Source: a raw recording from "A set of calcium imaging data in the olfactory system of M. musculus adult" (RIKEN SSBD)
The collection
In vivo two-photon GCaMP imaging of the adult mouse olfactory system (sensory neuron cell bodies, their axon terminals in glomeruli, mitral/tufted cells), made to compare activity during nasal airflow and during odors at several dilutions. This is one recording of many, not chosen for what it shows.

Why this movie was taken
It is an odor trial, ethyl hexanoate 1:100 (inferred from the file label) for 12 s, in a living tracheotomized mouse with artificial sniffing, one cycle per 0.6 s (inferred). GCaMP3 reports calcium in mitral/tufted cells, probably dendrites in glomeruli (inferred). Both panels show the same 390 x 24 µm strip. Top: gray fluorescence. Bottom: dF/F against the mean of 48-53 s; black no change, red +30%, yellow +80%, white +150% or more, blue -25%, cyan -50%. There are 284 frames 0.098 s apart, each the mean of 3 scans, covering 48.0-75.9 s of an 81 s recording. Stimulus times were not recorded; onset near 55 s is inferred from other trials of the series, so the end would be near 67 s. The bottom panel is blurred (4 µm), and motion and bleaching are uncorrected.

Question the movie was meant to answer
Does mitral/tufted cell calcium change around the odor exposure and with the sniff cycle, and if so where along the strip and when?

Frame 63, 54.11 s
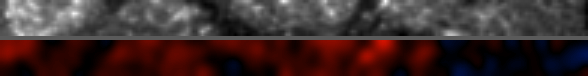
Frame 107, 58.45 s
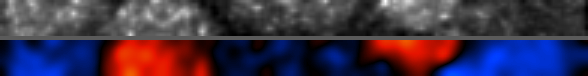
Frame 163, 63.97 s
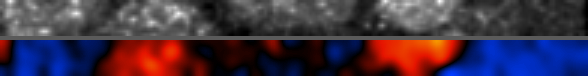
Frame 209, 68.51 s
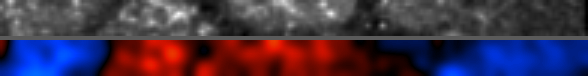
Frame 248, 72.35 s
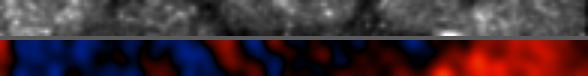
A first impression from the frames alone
One glomerulus goes through excitation, suppression, then deeper suppression when the odor stops. Seen: the end territory joins the odor response for about three sniffs (to about 42%), falls below baseline by about 57.3 s, drops further to about 25% low with almost no sniff rhythm after the inferred offset (67.9-69.5 s), and recovers by about 73 s. Known: periglomerular and short-axon cells can inhibit tufts, and lost glutamate input can also lower calcium. Inference: a drive that still supported weak sniff-locked activity during odor is withdrawn at offset before inhibition or receptor aftereffect ends, so the deeper dip exposes a slower suppressive process. A simple release of odor-driven inhibition predicts the opposite at offset. The sequence repeats in other trials according to the earlier summary.

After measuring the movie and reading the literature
After odor, one glomerulus barely follows clean-air sniffs
In four of four trials, one cluster of nerve endings in the mouse smell center was excited by an odor, then kept pulsing with each sniff around a lowered average, and when the odor ended it fell to its lowest point and followed the continuing sniffs at only a quarter to two-fifths of normal strength for about two seconds before slowly recovering.

The decisive tests for a cause, imaging of sensory axons, block of inhibition, varied odor duration and an air-only trial, cannot be run on these files. What follows is a description of one glomerulus in four trials, with an inferred mechanism.

The bright territory at the left end does what the first reader described. In trial 16 it rises 43% with the first odor sniffs, falls below baseline at about 57.2 s, averages -12% early in the odor, drops to -22% at 67.9-69.5 s, and returns to baseline near 73 s. The sequence repeats in 4 of 4 trials; one had not fully recovered by the end. In each trial all three post-offset sniff cycles tested lie below all fifteen odor cycles.

One detail changes the reading. Sniff-locked modulation during the odor is not weak: it is about as large as before, riding on a lowered level. Only at offset does it fall, to 24-41% of baseline in 4 of 4, still above noise, and it rebuilds over about six seconds. Airflow had not stopped: a nearby glomerulus increased its rhythm in 4 of 4. But the territory at the other end is also weakly modulated then, so the loss is not strictly unique to this glomerulus.

Much of the deeper dip follows from losing these transients. With decay constants from the other trials, this accounts for 72-87% of the fall, leaving 2-5% dF/F unexplained; a faster decay leaves up to 8% and a slower one none. So a modest extra suppressive step is possible, and the first reader's slow inhibition remains a serious rival. I favour adaptation of the input: odor can still drive adapted sensory neurons on each sniff, clean air hardly can until they recover. Against this, the response creeps up during the odor. Inhibition from the most excited glomerulus is disfavoured, since its switch-off should release this territory, although one trial shows a negative correlation.

The display is unlikely to have made this. Averaging three scans and blurring by 4 µm act equally before and after offset; the less smoothed gray panel shows the deeper level in 18 of 18 blocks per trial and the reduced rhythm in 16-18. Drift is up to 2 px in two trials, at most 0.5 px here in the other two. The excerpt ends at 75.9 s, limiting recovery estimates. Only one strip of a glomerulus is seen.

The nearest paper opened, PMC13066794, already reports post-odor suppression of odor-excited mitral/tufted glomeruli; PMC8059884 and PMC4585128 support reduced input. What I did not find is sniff-locking that survives the odor and then nearly lapses in clean air. The probable source paper could not be read. This is a modest new case of a known phenomenon.

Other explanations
1. Slow local inhibition or a mitral/tufted after-hyperpolarization outlasting the odor (the first reader's idea). Same time course predicted; the residual fall leaves room for it; nothing here separates it from input adaptation. About 35%, possibly mixed with it.
2. Lateral inhibition from strongly excited G4: predicts release when G4 switches off. Instead the dip deepens in 4 of 4; trial 18 has the weakest G4 (0.25) and lowest left territory (-0.134). Within-trial correlations are mixed (0.29, -0.58, -0.02, 0.27); the -0.58 in trial 17 is in its favour. About 5%.
3. Odor-evoked receptor inhibition alone: predicts recovery when odor leaves and no initial excitation. About 3%.
4. Airflow lapse at offset: refuted by G3 in 4 of 4. Under 2%.
5. Focus, drift, bleaching or averaging artefact: disfavoured by two low-drift trials, opposite sign in G3, recovery, all gray blocks agreeing. About 3%; no structural channel. An unsubtracted detector offset would make the true percentage fall larger.
6. Overlapping or mixed neuropil: not excluded; the dip is similar across x 10-85. About 2%.

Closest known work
Nearest: PMC13066794 (opened): mitral/tufted glomerular dendrites in mice; ON-responding glomeruli suppressed after odor, others rebounding. Same: post-odor suppression of an odor-excited glomerulus. Differs: population vectors, 5-s odors; passages read do not analyse sniff-locked rhythm. Left as new: the rhythm surviving the lowered mean during odor, then dropping to 24-41% of baseline at offset, in one glomerulus. It cites Patterson et al. 2013 (not opened).
PMC8059884 (opened): suppressed calcium usually with suppressed glutamate. Differs: passages read do not describe deepening at offset.
PMC4585128 (opened): habituation after 30 s odor attributed to sensory input. Differs: tests 1 min or more later, no clean-air rhythm.
PMC6597857 (opened): artificial inhalation; suppression detectable only with high ongoing activity. Differs: slow inhalation (0.25 Hz).
PMC13116878 (opened): airflow contributes to basal glomerular activity.
PMC3610170 (opened): sniff-triggered responses habituate within odor; no such post-odor loss in passages read.
PMC3578271 (abstract only): juxtaglomerular cells coding odor offset.

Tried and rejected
Drift/focus (registration, neighbour and gap controls; a first registration failed). Amplitude scaling with lower F. Airflow lapse. Lateral inhibition from G4. A phase shift marking odor-driven versus air-driven rhythm: none. My first claim that transient loss explains the offset fall almost completely: narrowed after leave-one-out decay constants left a residual in 4 of 4. G4 offset decay as an independent tau: unusable (0.7-1.0 s). Strict glomerulus specificity: weakened by the far-right territory.

